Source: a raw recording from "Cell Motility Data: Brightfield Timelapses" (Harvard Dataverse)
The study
Human lung fibroblasts (CCL-151) were embedded in 3D light-crosslinked PEG-peptide hydrogels carrying the RGDS adhesion peptide, with 0 or 10 mM of a self-assembling collagen-mimetic peptide linker (CMP1a), to test how the matrix affects cell motility. Cell type, gel make-up and culture details are inferred from the authors' matching 2024 paper; the files give only day and peptide dose.

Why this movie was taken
It is one of a set covering three gels per condition and two fields per gel, filmed in one session. This is gel 2, field 2, with 10 mM CMP1a (half of the linker reactive groups), at 37 C and 5% CO2. No stimulus during imaging is recorded. Grey is transmitted light (laser-scanned brightfield, 10x/0.3), with no fluorescent marker. There are 25 frames, 30 min apart, from 0 to 12 h (about 24 to 36 h after encapsulation); 1.248 µm per pixel, field 639 µm wide. Each frame is one fixed focal plane from a z-stack, so cells above or below it are blurred. Drift is not corrected: the whole field shifts by an estimated net 30 µm right and 30 µm up, in steps of up to about 30 µm, and focus can drift. Motion shared by all objects is not migration. Background brightness may be uneven and change. The field was not chosen for what it shows and may be uneventful.

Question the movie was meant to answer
Do the embedded cells move or change shape in the 10 mM CMP1a gel over these 12 h, beyond the shared drift, and if so how?

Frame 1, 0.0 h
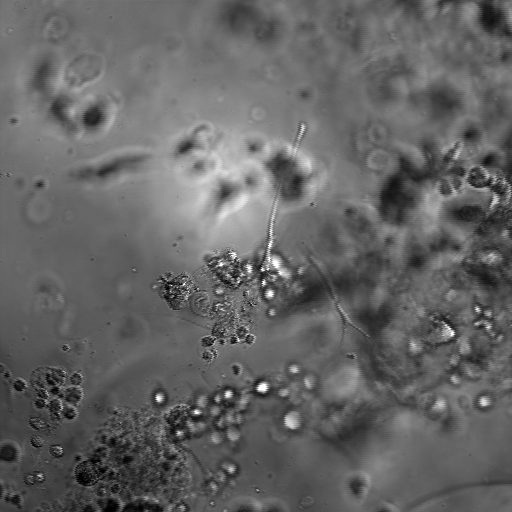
These are human lung fibroblasts, enclosed on all sides by a synthetic PEG-peptide gel. Fibroblasts in such gels grip RGDS through integrins, push out actin-driven processes stiffened by microtubules, and pull with myosin. Because the mesh is usually far finer than a cell, they generally advance only where they can cleave the peptide crosslinks, displace the network or find existing gaps. Here half of the linker reactive groups belong to a collagen-mimetic peptide that self-assembles into triple helices and fibrils, which could alter stiffness, local structure and the paths open to a cell. The movie asks whether cells extend, retract or relocate in this matrix.

About a day after encapsulation, the population is mixed. Some cells have already spread: one forms a slender process or spindle nearly 200 µm long, another thin process forks near one end, and an out-of-focus cell to their left is elongated, so at least some adhesion and protrusion has succeeded. Many others remain rounded, singly or in clusters. The granular clumps with small spherical bodies are probably dying cells and debris, though peptide aggregates cannot be excluded without a label. One frame cannot show which processes are advancing, so the slender ones are the structures to follow.

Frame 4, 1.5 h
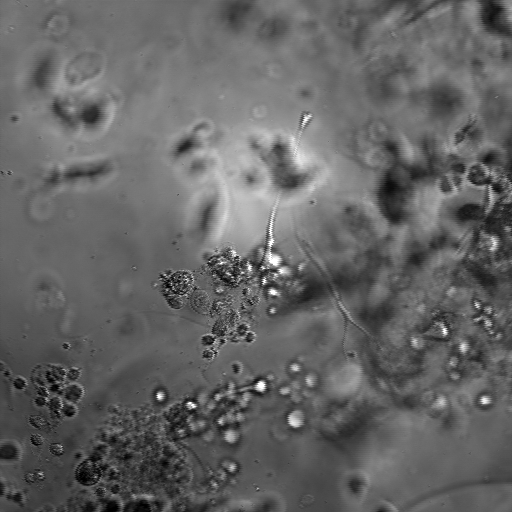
The spread fibroblasts are truly migrating, since shared drift is only a few micrometres here. The elongated cell at left pushes its leading end roughly 25-30 µm outward, away from the centre, over the first hour. The bulk of its rear draws in by some 40 µm between 0.5 and 1.0 h, while the front is still advancing, and leaves a thin tail that is gone by 1.5 h. Reach and pull overlap, as expected if actin-driven protrusion and myosin contraction run together and the last rear adhesions let go late. A second out-of-focus cell, near the centre, shifts by about 40 µm and turns its long axis. Speeds near 25 µm/h are brisk for a dense 3D mesh, so these cells may be using gaps or an interface rather than cutting every step. In the crowded region at right, a small tapered cell also moves about 30 µm, pointed end first.

The forked process lengthens, its upper end by some 30 µm and its lower branch less, although a tilt into focus could contribute. The long slender process loses its visible tip at 1.0 h and regains it slightly farther out, flared: either retraction and regrowth or a focus excursion. Most rounded cells stay put, so motility remains confined to the spread or tapered cells.

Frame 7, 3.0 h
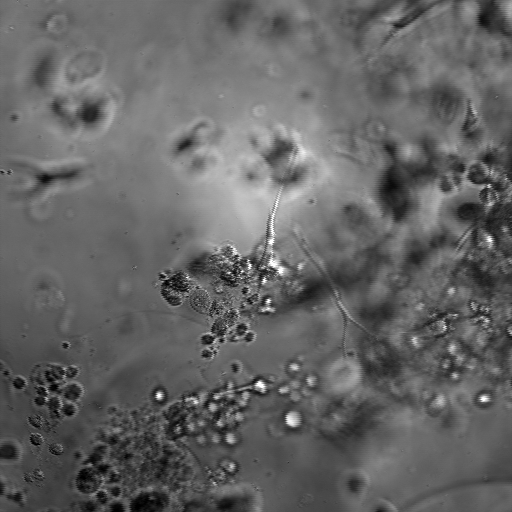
The spread fibroblasts keep crawling, but they advance and retract in separate bursts. The elongated cell at far left continues away from the centre: its front extends and splits into two arms, then its rear draws in by roughly 20-30 µm between 2.5 and 3.0 h. This time the main pull follows the reach, as expected of actin protrusion followed by myosin-driven rear release; the split front may be two protrusions competing for direction.

The out-of-focus cell near the centre shortens and looks rounder at 2.5 h, then appears elongated beside the granular clump at 3.0 h, some 60 µm from its 1.5 h position. Rounding between elongated states suggests it let go and repolarised. Such speed favours an existing gap or soft interface over steady crosslink cutting.

The long slender cell loses its flared tip and withdraws that end about 35-40 µm, its outer length thinning to a broken, beaded line at 2.0-2.5 h as a failing process might, while its opposite end becomes traceable farther past the clump, perhaps reversing direction. The small tapered cell at right advances about 20 µm behind a briefly forked front. The forked cell's upper end also recedes, so part of its earlier gain was temporary or focus-related. Most rounded cells remain in place.

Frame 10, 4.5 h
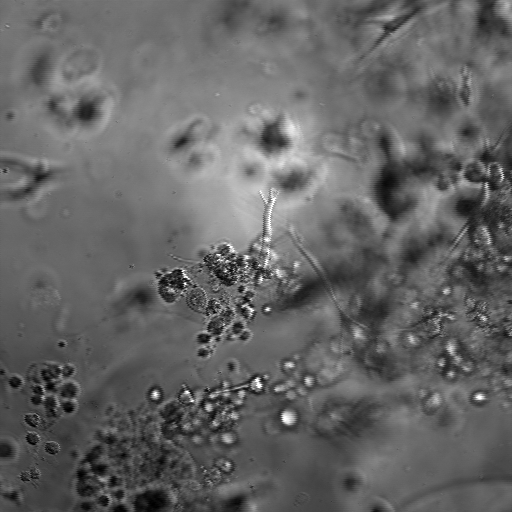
The long slender fibroblast abandons its outer process, then starts rebuilding it. Between 3.0 and 3.5 h that end shortens by roughly 75 µm, leaving a thicker, sharply focused stub, so focus loss alone is unlikely. Such fast recoil suggests tip adhesions failed under myosin-driven tension. The stub, already split into two small tips at 3.5 h, then regrows slightly, and its arms lengthen by 4.5 h, probably through renewed actin protrusion. This weakens my suggestion that the cell was reversing.

The small tapered cell in the crowded region at right travels about 30 µm, pointed end first, in steady steps: continuous migration rather than a burst. The out-of-focus cell beside the clump probably passes behind it and emerges on the far side by 4.0 h, roughly 80 µm away, again favouring an open route, then moves only about 10 µm by 4.5 h. As it passes, a thin process some 45 µm long appears at the clump's edge; it could belong to a living cell in the clump or be a fibre left by the traveller. The far-left cell spreads its two leading arms wider while its rear follows by about 20 µm. The forked cell's lower branch fades, through thinning, defocus or masking by rounded bodies there. Most rounded cells stay put.

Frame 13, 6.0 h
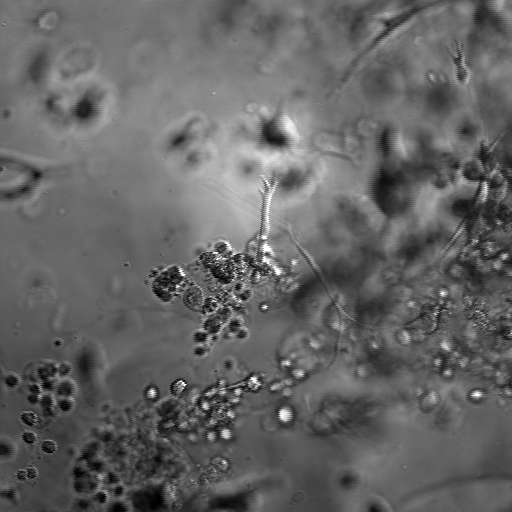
One fibroblast is now crawling far faster than the others: the out-of-focus cell that passed behind the clump travels about 110 µm in 1.5 h, curving away with its long axis turning to follow. It covers roughly 45, 38, then 32 µm per half-hour, almost without pause. About 75 µm/h is implausibly fast for cutting a path through crosslinks, so it is probably following an open gap or a gel surface.

Elsewhere protrusion dominates. The spindle at upper right lengthens its lower process by up to some 55 µm, though tilt into focus may add to this. The small tapered cell advances about 25 µm, its front splaying into finger-like arms. A thin strand now joins its rear to a dark cell nearer the right edge; the strand lies up to about 30 µm to the side of the route the small cell took, so it may be that neighbour's process rather than a trailing tail. The slender cell's forked stub regrows only about 15 µm, far slower than its recoil. The far-left cell's rear stalls and draws out a thin tail, while its lower arm darkens and thickens. The thin process at the clump's edge is gone by 6.0 h. The forked cell's lower branch reappears along its old course, making defocus or masking likelier than thinning. Most rounded cells remain still.

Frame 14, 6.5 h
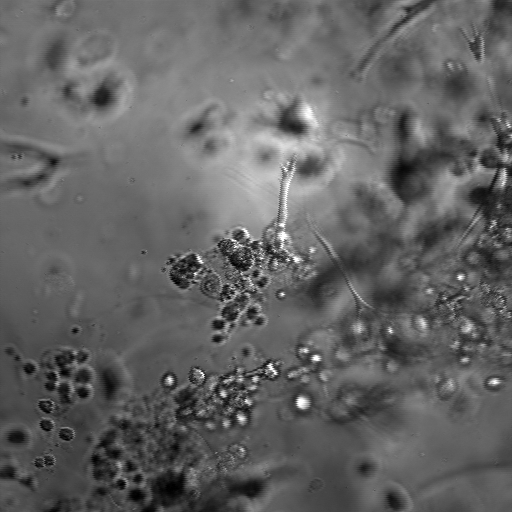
The fast out-of-focus fibroblast keeps crawling at nearly its earlier pace. After removing a shared drift of about 26 µm, it has travelled roughly 35 µm past the rounded cells at its left and toward the large granular cluster. Its long axis lies along its path, as in polarised migration. Sustaining about 70 µm/h again favours an open route over crosslink cutting.

The small tapered cell is now pulling its body up behind its front. Its rear advances 10-15 µm while its finger-like arms splay wider but gain little length, so the cell shortens. Myosin contraction drawing the body toward arms anchored in the gel would explain this.

On the slender cell's stub, one arm of the fork extends about 15 µm while the other stalls, perhaps competing protrusions. The forked cell's lower branch again largely disappears; given its earlier return, defocus remains as likely as retraction. The far-left cell pauses, and most rounded cells move only with the drift.

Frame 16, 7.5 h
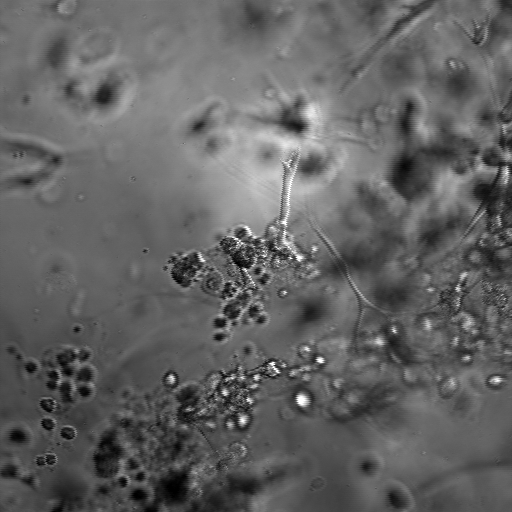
The crawling fibroblasts keep moving, and a second out-of-focus one joins them. Between the central clump and the forked cell, it travels about 45 µm obliquely past the clump, slower in the second half-hour, while its long shadow becomes compact: rear retraction probably, though tilt could shorten it too. The fast cell covers roughly another 40 µm by 7.0 h, then blends into the granular cluster, so its path becomes uncertain.

The small tapered cell continues its pull: its body shortens into a shallow cup between widely splayed arms as the rear advances about 18 µm, consistent with contraction toward a well-anchored front. The thin strand toward the dark cell at the right edge stays in place behind it instead of shortening with the advance, and broadens at that neighbour's end, which favours its being the neighbour's process over the small cell's tail. The upper-right spindle extends its lower tip another 30 µm, favouring real protrusion.

The forked cell's lower branch reappears for about 40 µm as a bright rounded body beside it shifts some 30 µm away. That body may have partly masked the branch, so defocus need not explain its last disappearance. Most rounded cells stay put.

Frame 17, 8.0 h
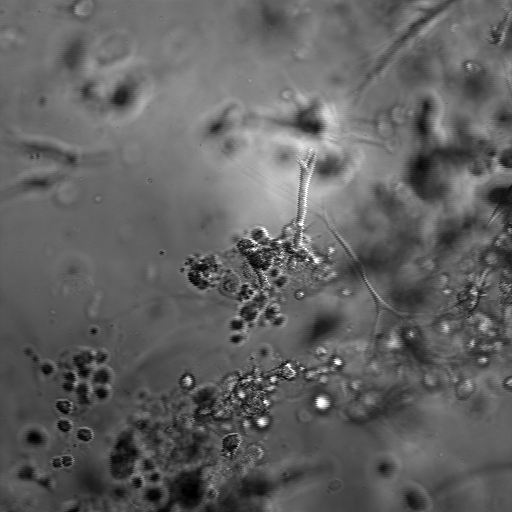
Contraction stands out this half-hour, after removing about 21 µm of shared drift. Near the right edge, a fibroblast's tapered process pulls its tip back roughly 25 µm toward its base, perhaps because tip adhesions released and the process drew in, though a focus change could contribute. The dark rounded body beside that base does not clearly enlarge, so there is no sign that the withdrawn material swelled it.

Beside the lower granular cluster, a compact, sharply focused body about 25 µm across now sits where only a thin process was visible. A cell may have pulled its body along that process or risen into focus; whether it is the lost fast cell cannot be told.

The out-of-focus cell near the forked cell re-elongates and shifts a little under 20 µm, keeping the pace of the previous half-hour. The small tapered cell narrows along one arm, suggesting one protrusion is winning, but the field edge cuts it off, along with most of the strand behind it. The slender cell's stub and the forked cell barely change, and most rounded cells just drift.

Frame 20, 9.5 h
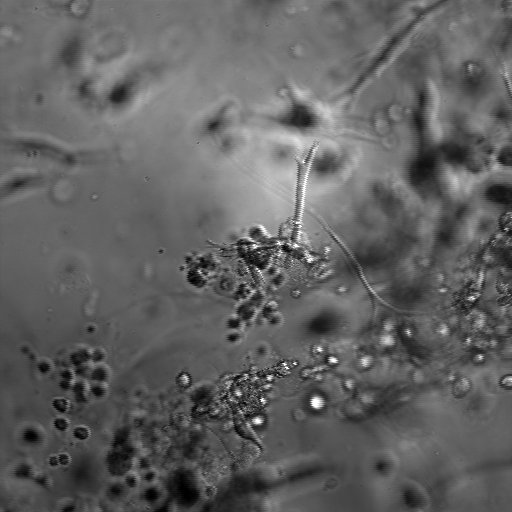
The fibroblasts are swapping protrusions and respreading, and one begins to leave; shared drift is only about 4 µm. At far left, the lower arm parts from the junction it shared with the upper one: its dark bulk shifts about 20 µm outward and a gap opens behind it by 9.5 h, while the upper arm and junction stay put. Either one of two overlapping cells is crawling off, or a cell is pulling its body out of old processes. In the forked cell, the lower branch loses about half its visible length between 9.0 and 9.5 h, while its side branch becomes traceable some 50 µm farther and lines up smoothly with the shaft. Tension may have shifted onto the side branch, though this lower branch has faded and returned before. On the slender cell's stub, one arm gains about 13 µm as the other stalls, as expected of competing protrusions.

The compact body by the lower cluster is not seen at 8.5 h, but a lobed body nearby becomes a tapered spindle about 55 µm long; if it is the same cell, its rounding was reversible and it is probably alive. From the central clump, a thin branched process emerges by 9.0 h and lengthens by 9.5 h, suggesting at least one live cell amid apparent debris. The upper-right spindle sharpens and its tip advances at least 15 µm, partly perhaps through focus. The out-of-focus cell near the forked cell advances about 18 µm by 9.0 h, then springs back some 20 µm and rounds, so it gains nothing. Most rounded cells only drift.

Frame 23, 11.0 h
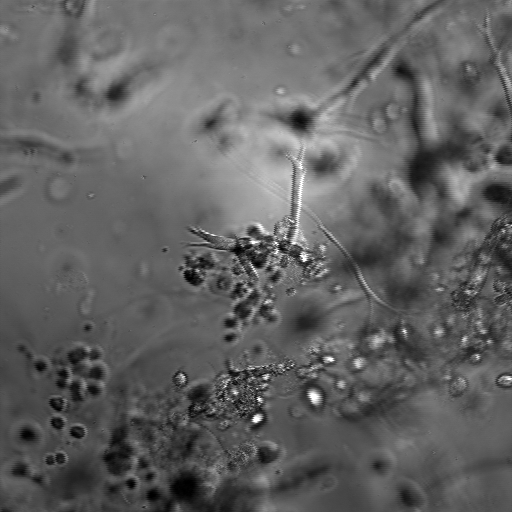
Several fibroblasts now push out new processes, while two give up ground they had gained; shared drift is only about 4 µm. The thin process from the central clump advances steadily, gains roughly 20-25 µm and thickens into two stout arms, as if cytoplasm is filling an anchored actin protrusion. That strengthens the case for a live cell there.

The upper-right spindle lengthens about 35 µm by 10.5 h, then pauses beside a dark out-of-focus cell; contact is possible but unproven. At the upper right edge, a fork-tipped process extends nearly 50 µm, along the course of the strand once taken for the small tapered cell's tail. That fits the strand having been this neighbour's process.

Below the lower cluster, the spindle rounds within half an hour and ends some 35 µm farther along its pointed direction, slipping out of focus, which suggests rear release and rapid contraction. The detached cell at far left edges farther outward, its rear clearing about another 20 µm. On the slender cell's stub, the longer arm collapses by 10.0 h to a shoulder beside a thinner arm, so "winning" was temporary. The forked cell's lower branch returns as its side branch becomes less traceable, weakening my idea of shifted tension. Most rounded cells stay put.

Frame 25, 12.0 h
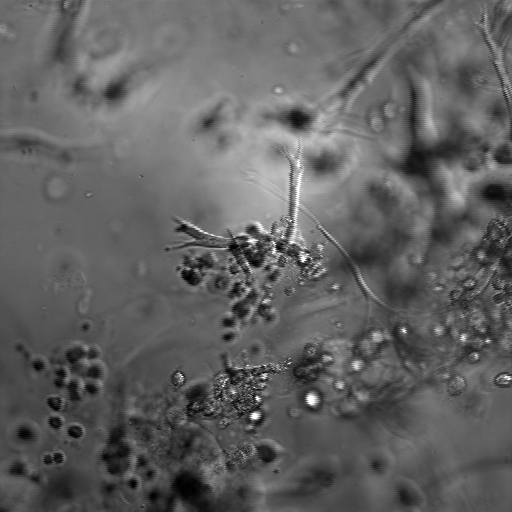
The fibroblasts end the 12 h still crawling and exchanging protrusions; shared drift is only about 3 µm. The out-of-focus cell between the central clump and the forked cell, which had been shuttling back and forth, now commits: it elongates and shifts about 14 µm by 11.5 h, then apparently jumps some 45 µm, as a dark granular body appears beside the lower cluster where the path leads. That burst fits rear release after a slow reach, though identity across the jump is inferred.

The live cell in the central clump keeps pushing both stout arms outward, about 20 µm each, and splays them apart. On the slender cell's stub, the collapsed arm remains a shoulder; instead the side arm that had stalled gains about 12 µm and forks at its tip by 11.5 h, so the lead has passed to another protrusion. The forked cell loses 60 µm or more of its faint upper end by 11.5 h, then shows a flared tip: recoil and renewed protrusion, or partly defocus.

The cell that detached at far left passes out of the field by 11.5 h, leaving the upper arm and junction unmoved behind it. Most rounded cells never relocated, so motility in this gel belongs to a minority of spread or tapered cells.

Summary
Lung fibroblasts move in 3D by gripping RGDS through integrins, pushing out actin-driven processes and pulling with myosin. Here a minority of spread or tapered cells did this, while most rounded cells only drifted. From 0 to 4 h the elongated cell at far left moved outward, reach and rear pull partly overlapping, with a marked pull at 2.5 to 3.0 h. The slender cell lost about 75 µm of process between 3.0 and 3.5 h, probably by failed tip adhesion. It then regrew more slowly through alternating forked arms, ending still shorter than it began. An out-of-focus cell crawled from the centre past the clump from the start, reaching about 75 µm/h from 4.5 to 6.5 h, probably along a gap or surface, before its track was lost near the lower cluster around 7.5 h. A small tapered cell advanced steadily, later behind splayed arms; the thin strand behind it was probably a neighbour's process, since a stout process later grew along the same course. From 8 to 12 h cells exchanged protrusions and some still relocated: a cell parted from the far-left junction and left the field, one cell near the lower cluster apparently rounded and respread, the upper-right spindle continued a lengthening begun hours before, and a live cell pushed two stout arms from the central clump. Protrusion and retraction were both reversible, so extension alone did not predict net travel.

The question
Yes: some embedded cells both move and change shape beyond the shared drift. Relocation is best supported by the far-left cell (0 to 4 h, and the detached cell at 8 to 11.5 h), the small tapered cell (0 to 7.5 h) and the fast out-of-focus cell (0 to 7 h). Shape change is clearest in the slender cell, long at 0 h, a forked stub at 3.5 to 4.5 h and partly regrown by 9.5 h, and in the central clump's arms (9.5 and 12 h). The movie answers only partly: a single focal plane hides depth movement, some branch losses may be defocus, and identity across jumps is inferred. One field cannot show what CMP1a contributes; a 0 mM field from the same set also has forked, lengthening processes, so the peptide is not required for those.

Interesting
First, one cell sustained about 75 µm/h with its long axis along its path. It may have been using a void, soft channel or gel boundary. Elsewhere, cells following built-in micro-interfaces in a hydrogel averaged about 38 µm/h along their main axis (PMC10980809), so an interface is plausible. I am fairly sure of the movement, much less of the route. Fluorescent gel or embedded beads, imaged in 3D with and without an MMP inhibitor, would test this.

Second, protrusions repeatedly split at their tips, in the slender cell, the tapered cell and the clump cell, with arms gaining and losing. Tips may divide around local obstacles, or through competition between actin fronts. Forks also form without CMP1a, so peptide fibrils cannot be the only cause. Live actin imaging with labelled gel would show whether splitting coincides with matrix structure.

Third, a long-branched cell emerged from a clump that looked like dying cells and debris. A thin process had already appeared at that clump's edge from 3.5 to 5.5 h and then vanished. Surviving cells may shelter there, or simply spread late. I am confident that at least one cell was alive; whether the neighbours were dead is uncertain. Live/dead staining and backward tracking through the z-stack would tell.

